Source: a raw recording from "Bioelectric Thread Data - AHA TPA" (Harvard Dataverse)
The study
The authors seed Matrigel-coated fibrin threads with human iPSC-derived cardiomyocytes (WTC-GCaMP6f line) plus, in the protocol, 5% cardiac fibroblasts. The threads are meant to carry excitation between pieces of heart tissue. Fabrication conditions, including cell density and cell purity, are compared.

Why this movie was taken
It is one of a set of microscope videos of threads in culture; the calcium films listed cover unpurified cells at days 3 and 5 and purified cells at days 3, 5 and 7. Here the cells are unpurified, 5 days after seeding, with no stimulation recorded. Top: GCaMP6f fluorescence in grey, brighter where there is more calcium or more cells. Bottom: the same field as smoothed dF/F against each pixel's 10th percentile, damped in dim areas. It is qualitative: the camera is non-linear and motion is not corrected, so movement can mimic signal, and whole-field shifts may be stage or camera shake. 265 frames, 33.4 ms apart, 0-8.81 s, the whole recording, shrunk from 1920x1080, one fixed contrast (gamma 0.7). Scale unknown; magnification differs between movies. Use of a contraction blocker is not recorded.

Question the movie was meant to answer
Does calcium fluorescence in the unstimulated thread change over time, and if so where, when and how uniformly along it?

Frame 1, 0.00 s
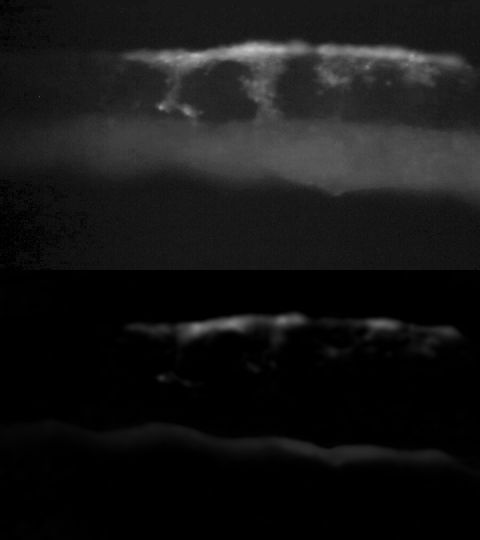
The preparation is a Matrigel-coated fibrin thread carrying human iPSC-derived cardiomyocytes that express GCaMP6f, with non-myocytes left in because the cells were not purified. GCaMP6f brightens when it binds cytosolic calcium. In working cardiomyocytes, an action potential opens L-type channels, the entering calcium releases more from the sarcoplasmic reticulum, and SERCA and the sodium-calcium exchanger then clear it. Immature iPSC-cardiomyocytes often fire spontaneously, and gap junctions can spread that activity, so the unstimulated recording asks whether these cells beat and whether they do so together.

By day 5 the cells have settled unevenly. They form a dense strip along one margin of the thread, with a dim notch near its middle, and clusters reach inward from it, some as far as a broad hazy band with a lumpy outer contour, probably a thick, out-of-focus mass of cells. Whether cells connect across the notch cannot be told from brightness alone.

Much of the strip already sits above its own baseline in dF/F, most strongly in patches on both sides of the notch. Either its calcium is partly raised, or it occupies a position that it later leaves, and one frame cannot decide. The hazy band's far edge, without resolved cells, also shows signal, which favours position.

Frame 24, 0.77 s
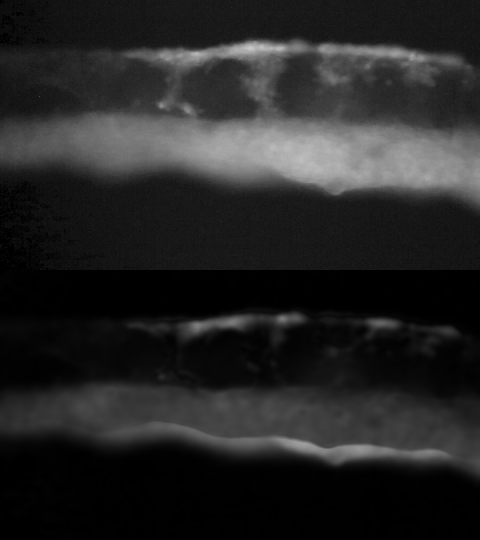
The cells in the hazy band are entering a calcium transient. The band holds a low, steady level through 0.53 s, starts up at about 0.57 s, then brightens steeply through 0.63 and 0.77 s. It rises along its whole visible length within about one frame, with no wavefront I can resolve, so excitation probably spreads quickly through coupled cardiomyocytes. The background and dense strip stay nearly constant, which argues against a lamp change.

Until about 0.60 s the thread creeps slowly toward the band's side, probably the tail of recoil from an earlier beat. It then reverses toward the strip's outer side, less than 0.1 s after calcium begins to rise, as expected if contraction follows calcium. The inward clusters shift with it and lose some dF/F.

The strip keeps almost the same dF/F pattern, so its raised signal at the start was not an ongoing beat. Its cells may be non-myocytes, quiescent or uncoupled myocytes, or debris. Beyond the strip's non-tapered end, however, a faint patterned layer on the thread begins to glow, and it is brighter at the margin than beside the band, so sparse active cells probably lie there too.

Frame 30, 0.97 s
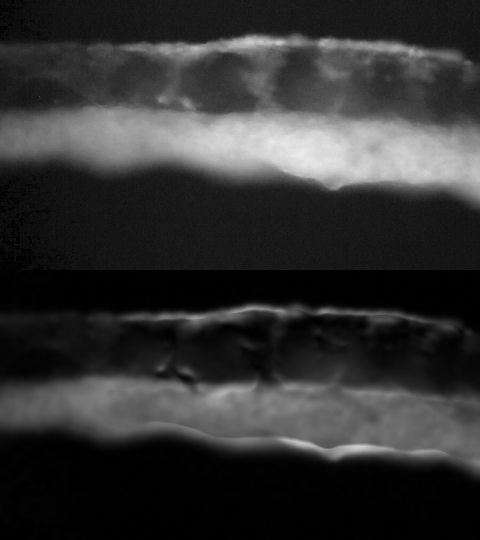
The coupled cells of the hazy band are still loading calcium, and the thread is now moving much faster. The band brightens along its whole length in every frame without a clear plateau, its rise above rest growing by more than half since 0.77 s. A rise still under way 0.4 s after onset is slow. The indicator itself responds within tens of milliseconds in vitro [PMC5138832], so immature cells are a likelier cause: untreated iPSC-cardiomyocytes can lack detectable T-tubules [PMC8217550], and limited sarcoplasmic release and staggered activation could stretch the rise further.

The band and strip shift together toward the strip's outer side, now about three times as far as at 0.77 s. The tapered end moves little more than half as far as the rest, so the thread bends or pivots, which fits troponin-triggered crossbridge shortening better than stage shake.

The strip is probably carried passively: its broad dF/F patches give way to a thin outer rim, and the band gains a similar inner rim, as moving edges would produce. So the strip's initial "raised" signal probably reflected resting position rather than calcium or cell type. The glow between the clusters rises too; near the band it may be scattered light, but the patchy layer beyond the strip's non-tapered end looks like cells.

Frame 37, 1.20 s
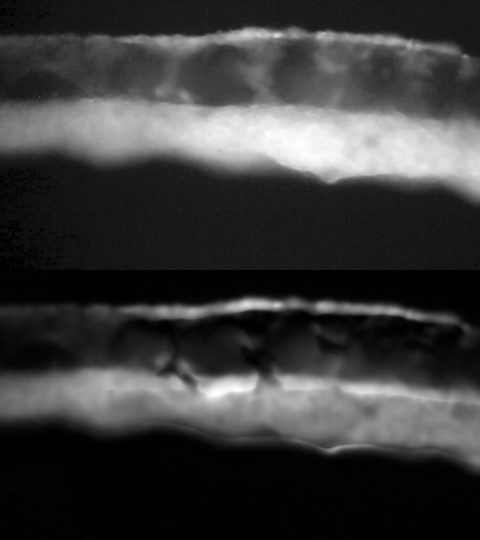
The band's cardiomyocytes are still holding and gaining calcium, while the thread moves farther in the same direction. GCaMP6f dF/F climbs through the band's interior along its whole length with no sign of decay, now about 0.6 s after the rise began. Calcium entry and release therefore probably still exceed removal, although pooling of many cells could delay the apparent peak.

Both strip and band travel smoothly toward the strip's outer side without reversing, and the strip's tapered end has moved only about two-thirds as far as the other end. Smooth but unequal travel favours sustained shortening that bends or pivots the thread, with crossbridges still recruited, over vibration or stage drift.

The leading rims of both structures widen while the band's trailing rim fades, as displacement predicts, so the brightest dF/F is not the strongest calcium. The strip's dark interior supports passive carriage. The glow between the clusters rises with the band; its patchy pattern on the thread beyond the strip's non-tapered end, with a dark gap right beside the band, fits active cells there better than scattered light.

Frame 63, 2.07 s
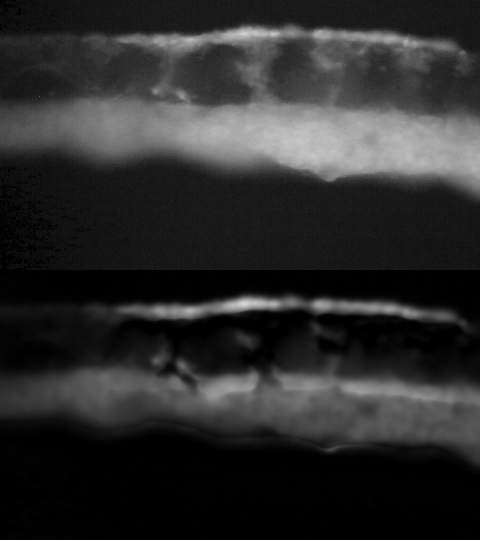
The band's cardiomyocytes pass their calcium peak and begin to relax. GCaMP6f levels off at about 1.33-1.50 s, roughly 0.9 s after the rise began, then falls along the whole visible length, with the steepest loss after 1.77 s. Removal now exceeds entry and release, probably through SERCA and the sodium-calcium exchanger, though indicator unbinding also shapes the decay.

The thread moves farthest at about 1.50-1.64 s, after calcium levels off, then swings back. By 2.07 s it is near its 1.20 s position, yet the band's interior is clearly dimmer, so displacement alone cannot explain the signal. Movement that trails calcium in both directions fits crossbridges detaching as troponin loses calcium, with elastic fibrin probably helping recoil.

The strip brightens only slightly while its rim widens and narrows with position, again suggesting passive carriage. The glow between the clusters fades with the band. At the peak it formed a patterned layer beyond the strip's non-tapered end, brightest at the far margin and darkest in an arched gap beside the band. Scattered band light would do the opposite, so sparse active cells on the thread probably beat with the band, while the smoother glow between the clusters could still be scatter.

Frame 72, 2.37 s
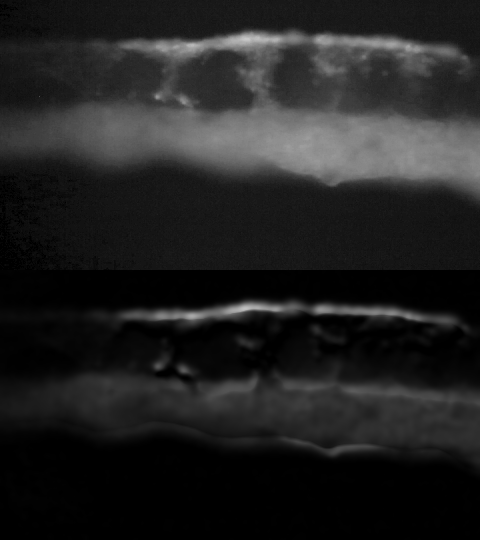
The band's cardiomyocytes are in the late phase of relaxation, with calcium removal still outpacing any release. GCaMP6f dF/F in the band's interior falls smoothly to roughly half its 2.07 s level, and it does so together along the whole visible length. No segment stays lit or re-fires, so the cells appear to share one long transient, although blur could hide small differences. Some signal remains above baseline about 1 s after the peak. SERCA uptake that is still immature probably contributes to this slow clearance, along with indicator unbinding and staggered cells.

The thread keeps swinging back toward its starting position without pausing, as expected if crossbridges detach and the stretched fibrin recoils. The band's far rim brightens while its interior dims, so that gain comes from the returning edge. The strip and clusters ride back with the band. The clusters' paired bright and dark patches fit displacement, and nothing shows they have a transient of their own.

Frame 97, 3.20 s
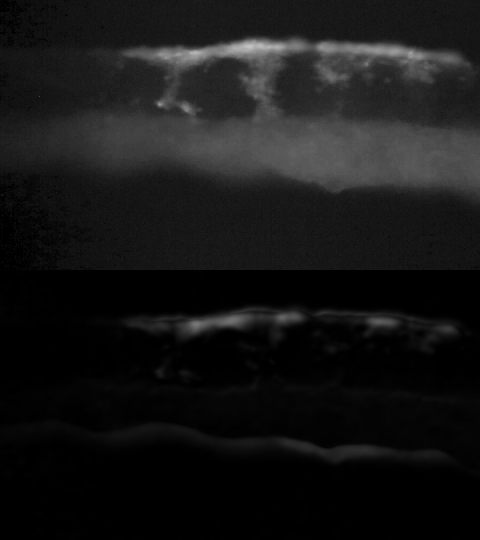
The band's cardiomyocytes finish clearing calcium and return to diastole. Their GCaMP6f dF/F falls quickly until about 2.80 s, then tails off, reaching almost baseline along the whole visible length by 3.20 s. A slowing fall is expected as SERCA and the exchanger work on ever less calcium. The whole transient has lasted roughly 2.5 s, long even for immature iPSC-cardiomyocytes. Slow removal probably contributes, but a prolonged action potential or cool medium could too. No segment re-fires, so the cells are now resting between beats.

The thread's recoil slows but does not stop: at 3.20 s it is still displaced by somewhat over a tenth of its full swing and creeping back, as residual crossbridge tension and viscoelastic fibrin would allow. As it settles, the strip's outer rim fades and the patches beside the notch reappear, much as they looked before the beat. Their return while band calcium is lowest strengthens the reading that they mark resting position. The band's persistent far rim fits the same explanation, and the glow between clusters has faded too.

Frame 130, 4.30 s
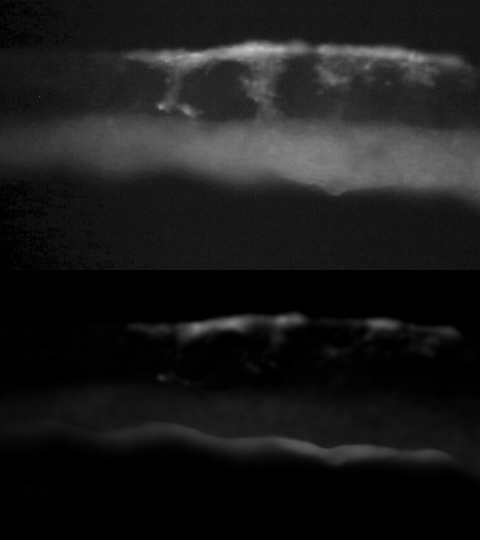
The band's cardiomyocytes rest for about a second, then fire a second spontaneous transient. GCaMP6f in the band falls slightly further and stays low through 4.20 s, starts up at about 4.24 s and has clearly risen along the whole visible length by 4.30 s. The first rise began near 0.57 s, so the interval is roughly 3.7 s, or about 16 beats per minute, from a single interval. Pacemaker currents and calcium-exchanger current probably depolarise some cells to threshold, and gap junctions recruit the rest. No origin or wavefront is resolved, so the pacemaker could lie outside the field.

The thread creeps back ever more slowly right up to the new beat, losing the strip's outer rim, as residual tension and viscoelastic fibrin would allow. It then barely moves as the band lights up, so this upstroke is calcium rather than displacement, and calcium again leads contraction. The strip's pattern stays unchanged, giving no sign that it joins this early phase.

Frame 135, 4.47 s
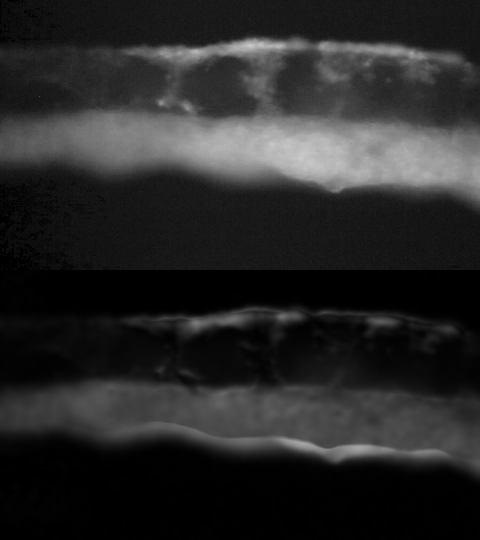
The band's cardiomyocytes are in the steep upstroke of their second transient, and contraction has now followed. GCaMP6f in the band climbs in every frame without levelling off, so calcium entry and release still far exceed removal. Its dF/F rises fairly evenly along the whole visible length with no resolved wavefront, as in the first beat. The brightest raw segment, near the small bump, therefore probably holds more or better-focused cells rather than a pacemaker.

The thread starts shifting toward the strip's outer side at about 4.31-4.34 s, under 0.1 s after calcium begins to rise. The strip again gains a thin outer rim and the band an inner one. This repeat supports excitation-contraction coupling over chance shake.

The glow between the clusters returns with the band and now outlines dark gaps, reaching the thread margin beyond the strip's non-tapered end. That margin brightens more than the arched gap lying right beside the band, and the background on the band's other side stays dark, so blur and scattered band light explain this poorly. A sparse layer of active cells on the thread, firing with the band, is more likely.

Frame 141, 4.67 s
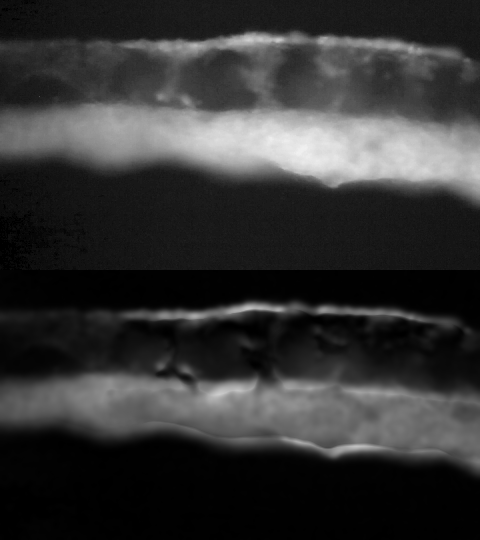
The band's cardiomyocytes keep loading calcium in their second transient, and the shortening that follows now carries the whole thread farther toward the strip's outer side. GCaMP6f dF/F in the band's interior rises in every frame along its whole visible length with no plateau. At a similar stage the first beat was also still climbing, so the slow rise appears to repeat, as expected if the same immature calcium-handling machinery is re-engaged.

The strip's broad patches fade while its outer rim thickens, and the band's inner rim strengthens, repeating the first beat's displacement pattern. The main cluster column that reaches the band stays dark in dF/F because it has moved off its resting place. Followed as it moves, it brightens modestly with the beat, much as the gaps around it do, so its cells may be active or may simply lie within the glow; non-myocytes or uncoupled myocytes remain possible.

A thin oblique strand leaving the band brightens more than its surroundings even when followed with the thread, so it probably holds active cells. The smooth glow near it is strongest toward the band, which fits scattered band light there, unlike the patterned glow beyond the strip's non-tapered end.

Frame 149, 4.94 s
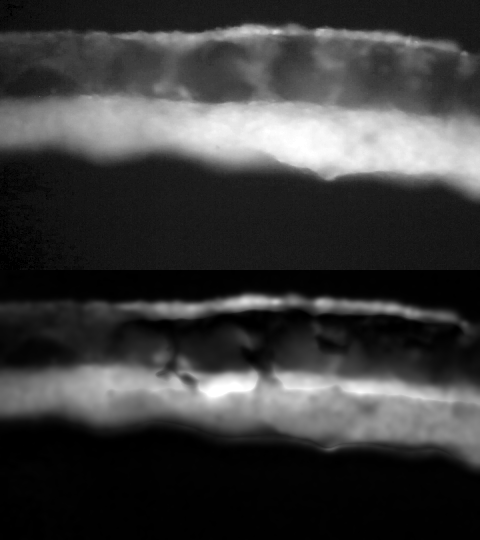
The band's cardiomyocytes are still loading calcium in their second transient, roughly 0.7 s after it began, and their contraction keeps bending the thread. GCaMP6f dF/F in the band's interior climbs in every frame along the whole visible length with no decay, including the segments that look dim in raw fluorescence. At this stage the first beat was also still rising, so entry and release probably outlast removal in each beat. The brightest segment is close to white, so a plateau there could be clipping.

The thread travels steadily toward the strip's outer side without reversing, consistent with crossbridges still being recruited. The band's far rim thins as its inner rim widens, but the inner rim breaks where the main cluster column joins. That column was already bright at rest, so the break supports displacement as the rim's cause. Followed with the thread, the column has brightened by about a third, no more than the gaps beside it, so it shows no transient separable from the surrounding glow. The strip's signal remains confined to its leading edge, consistent with passive carriage.

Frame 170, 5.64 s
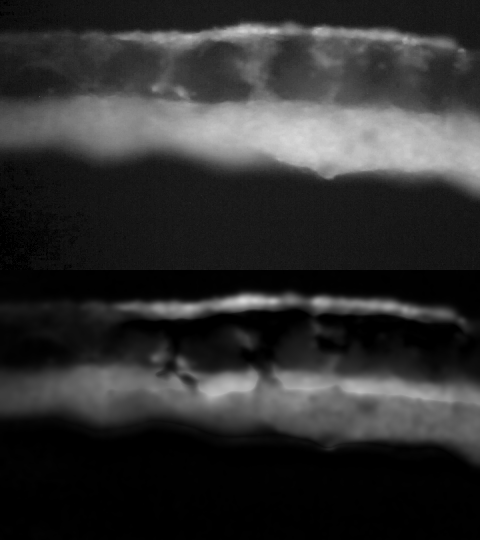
The band's cardiomyocytes reach their second calcium peak and turn to removal. GCaMP6f levels off at about 5.1-5.2 s, roughly 0.9 s after this transient began, then falls along the whole visible length, fastest after about 5.4 s. The first beat had nearly the same rise time, so the slow transient looks like a reproducible property of these coupled cells. No segment visibly lags, although clipping could hide detail in the brightest one.

Contraction trails again. The thread is farthest toward the strip's outer side at about 5.2-5.4 s, then begins to recoil, and the band's far rim faintly returns. At 5.64 s it is still displaced at least as far as at 4.94 s, yet the band is much dimmer, so the loss is calcium. Crossbridges probably still hold tension as calcium drops.

The band's inner rim dims sharply while still displaced, so it carries calcium signal as well as movement. The strip's rim barely dims, again suggesting passive carriage.

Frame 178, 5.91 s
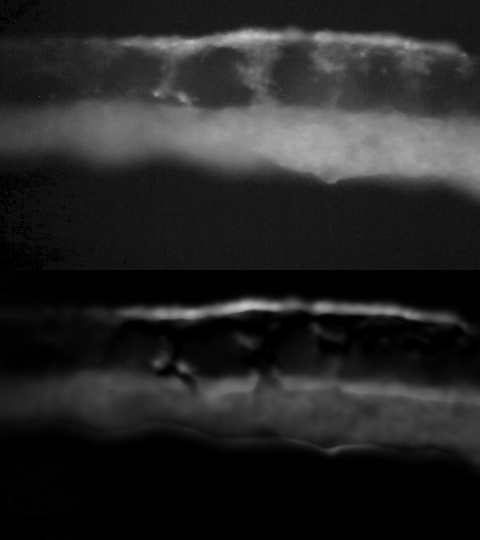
The band's cardiomyocytes are in the fast part of their second relaxation, with removal by SERCA and the sodium-calcium exchanger well ahead of release. GCaMP6f dF/F in the band's interior falls in every frame to somewhat over half its 5.64 s level. The loss runs along the whole visible length, with no segment staying lit or re-firing. The first beat declined at a similar rate about this long after its onset, so the decay, like the rise, looks reproducible in these coupled cells.

The thread recoils smoothly but is still well displaced, so tension outlasts much of the calcium signal, as expected with slow crossbridge detachment and viscoelastic fibrin. The band's far rim brightens as its interior dims, which marks the returning edge.

The strip's rim stays bright while band calcium falls, further supporting passive carriage. The glow between the clusters fades with the band, leaving the clusters themselves bright and sharper, as if a veil lifted from them. Scattered band light could account for the smooth glow near the band, but the patterned layer beyond the strip's non-tapered end fades too, which fits sparse active cells relaxing with the band.

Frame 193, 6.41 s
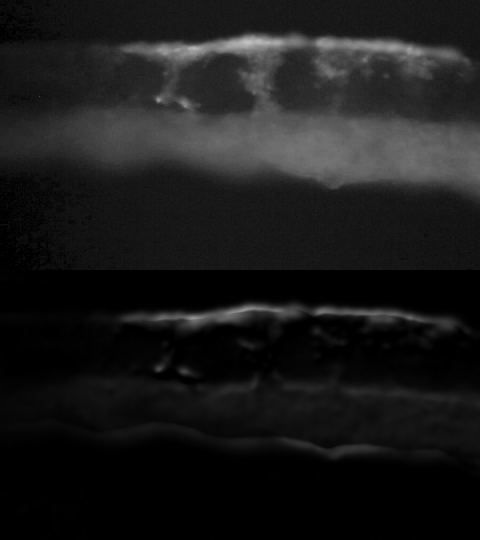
The band's cardiomyocytes are finishing the second relaxation, and calcium removal is slowing as less remains to be pumped. GCaMP6f dF/F in the band's interior drops steeply until about 6.2 s, then more gently, leaving a faint signal above baseline along the whole visible length. No segment re-fires or stays lit. About 2.2 s after onset the first beat was at a similar stage, so both halves of the transient now repeat, pointing to a stable property of these coupled cells.

The thread keeps recoiling, strip and band moving back by similar amounts, as expected if crossbridges detach and the fibrin bends back as one piece. It has not yet settled: the strip keeps a thinning outer rim while its resting patches start to reappear beneath it. The strip's raw fluorescence changes little as the band dims, again suggesting passive carriage. The band's far rim now outshines its interior, marking the returning edge rather than new calcium.

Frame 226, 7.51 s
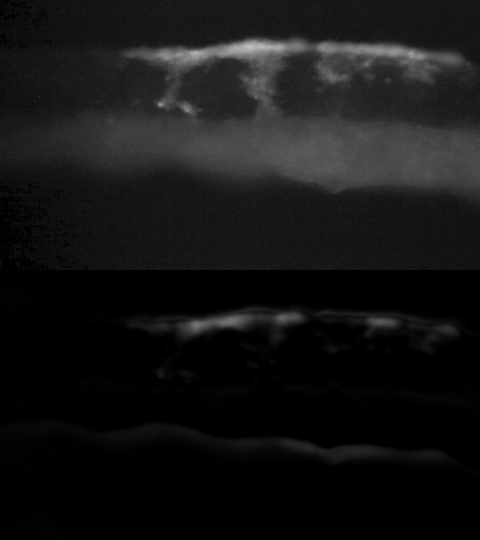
The band's cardiomyocytes finish clearing calcium from their second beat and enter diastole. GCaMP6f dF/F in the band's interior fades gently to near baseline by about 6.9-7.1 s, along the whole visible length, then stays low. The transient lasted about 2.7 s, close to the first. No segment re-fires by 7.51 s. The earlier interval of about 3.7 s would put the next beat near 7.9 s, so this quiet is expected; slow pacemaker depolarisation may be under way, but a calcium reporter cannot show it.

The thread keeps creeping back after calcium has settled, with strip, clusters and band moving together and ever more slowly. Residual crossbridge tension and viscoelastic fibrin probably explain this lag. The strip's outer rim thins to a faint line as its resting patches return beside the notch, again while band calcium is low, so they mark position. The band's far rim outlasts its dark interior for the same reason.

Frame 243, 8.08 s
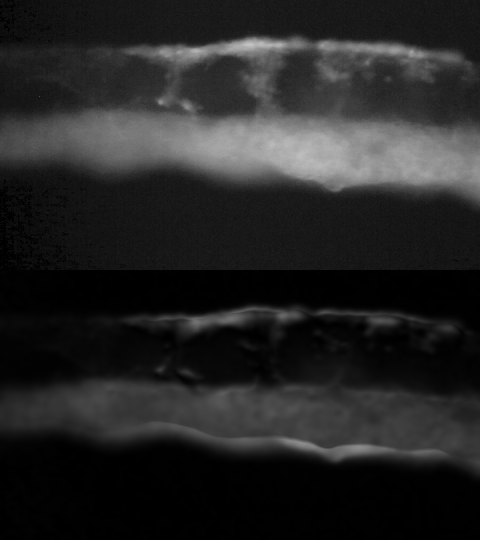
The band's cardiomyocytes fire a third spontaneous beat almost exactly when the earlier interval predicted. Their GCaMP6f dF/F stays near baseline until about 7.88 s, is clearly up by 7.98 s and climbs further by 8.08 s. Onsets near 0.57, 4.24 and 7.88 s give two intervals of about 3.65 s, so the rhythm looks regular, at about 16 beats per minute. That is consistent with one dominant pacemaker, probably driven by slow depolarisation and reaching the rest through gap junctions. The band again rises along its whole visible length without a resolved wavefront, so the pacemaker's location stays unknown.

The thread is nearly still as calcium first rises, but it starts this beat slightly farther toward the strip's outer side than the last, by less than a tenth of its swing, from incomplete recoil or slow stage drift. By 8.08 s the strip's outer rim has sharpened, so contraction follows calcium for a third time. The band's far rim brightens because calcium rises before that edge has moved away. The strip's resting patches do not brighten with the band, again giving no sign that its cells join. The glow between the clusters returns with the band, as before.

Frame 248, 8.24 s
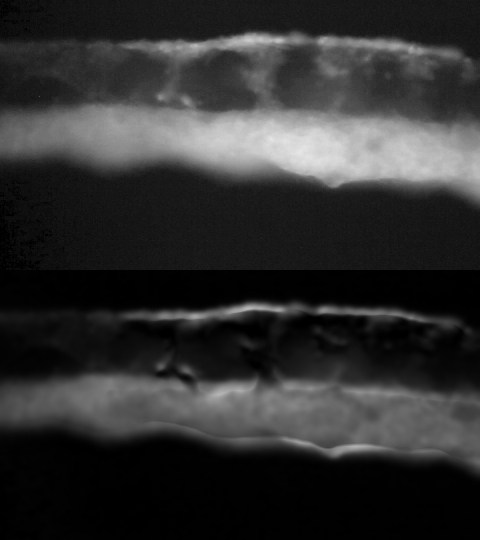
The band's cardiomyocytes are in the steep upstroke of their third transient, about 0.35 s after it began, and contraction is now clearly moving the thread. GCaMP6f dF/F in the band's interior climbs in every frame along its whole visible length, without a plateau or resolved wavefront. The second beat looked much the same at this stage, so calcium entry and release, presumably through the same L-type channel and sarcoplasmic route, again outpace removal. A few small interior patches rise less, perhaps from fewer active cells or from texture shifting with the thread.

Strip and band travel together toward the strip's outer side. The strip's resting patches fade as its outer rim thickens, and the band gains an inner rim, broken again at the main cluster column, which brightens no more clearly than the glow around it. The oblique strand brightens as in the earlier beats. It gains on its surroundings even when its movement is followed, so calcium in strand cells is the likelier cause than shifting alone.

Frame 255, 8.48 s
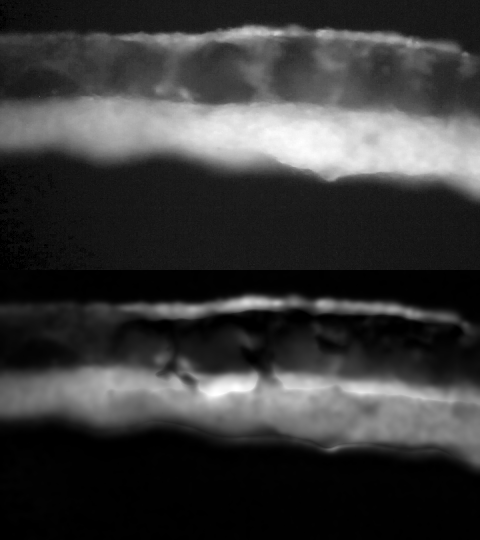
The band's cardiomyocytes keep loading calcium in their third transient, now about 0.6 s after onset, and their contraction carries the thread farther. GCaMP6f dF/F in the band's interior climbs in every frame along its whole visible length without levelling off, so calcium entry and release probably still exceed removal. The first two beats peaked about 0.9 s after onset, so this peak would fall near 8.8 s, as the recording ends.

Strip and band travel steadily toward the strip's outer side, about a third less near the strip's tapered end than at the other end. A bending or pivoting thread would move unevenly like this, whereas simple stage translation would not.

The band's inner rim widens and becomes brightest between the two cluster columns, where newly arrived band and raised calcium probably add together. The far rim thins to a line while the interior brightens, so displacement cannot explain that gain. The main cluster column stays dark in dF/F, though followed with the thread it brightens about as much as its surroundings, so its own activity cannot be separated from the glow.

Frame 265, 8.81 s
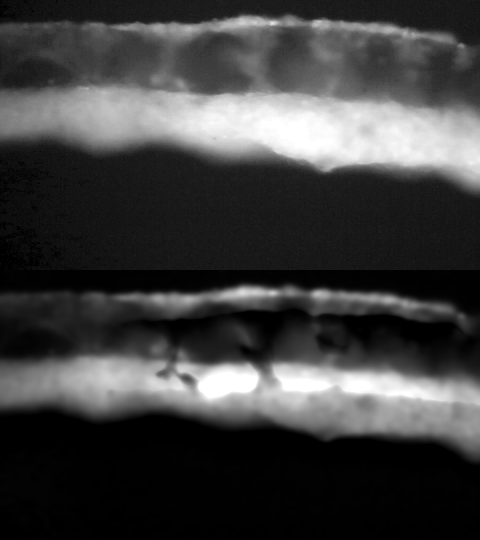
The band's cardiomyocytes approach the peak of their third transient as the recording ends, about 0.9 s after onset. GCaMP6f dF/F in the band's interior still rises along the whole visible length, but with little change over the last frames and no decay. Calcium entry and release are therefore probably nearing balance with removal, as at the first two peaks, though the turn to relaxation is not captured.

Contraction carries the thread farther toward the strip's outer side, again less near the tapered end, supporting bending or pivoting. The band's far rim disappears while its inner rim reaches display white, so calcium there can no longer be separated from newly arrived band. The main cluster column has brightened only about as much as the glow around it. Beyond the strip's non-tapered end the thread again shows its patterned glow around a dark gap beside the band, probably sparse cells firing with the band.

Overall, the unstimulated thread beats about every 3.7 s, with calcium leading movement each time. The band fires without a resolved delay along it, whereas the strip's signal mostly tracks displacement, so its participation remains unproven.

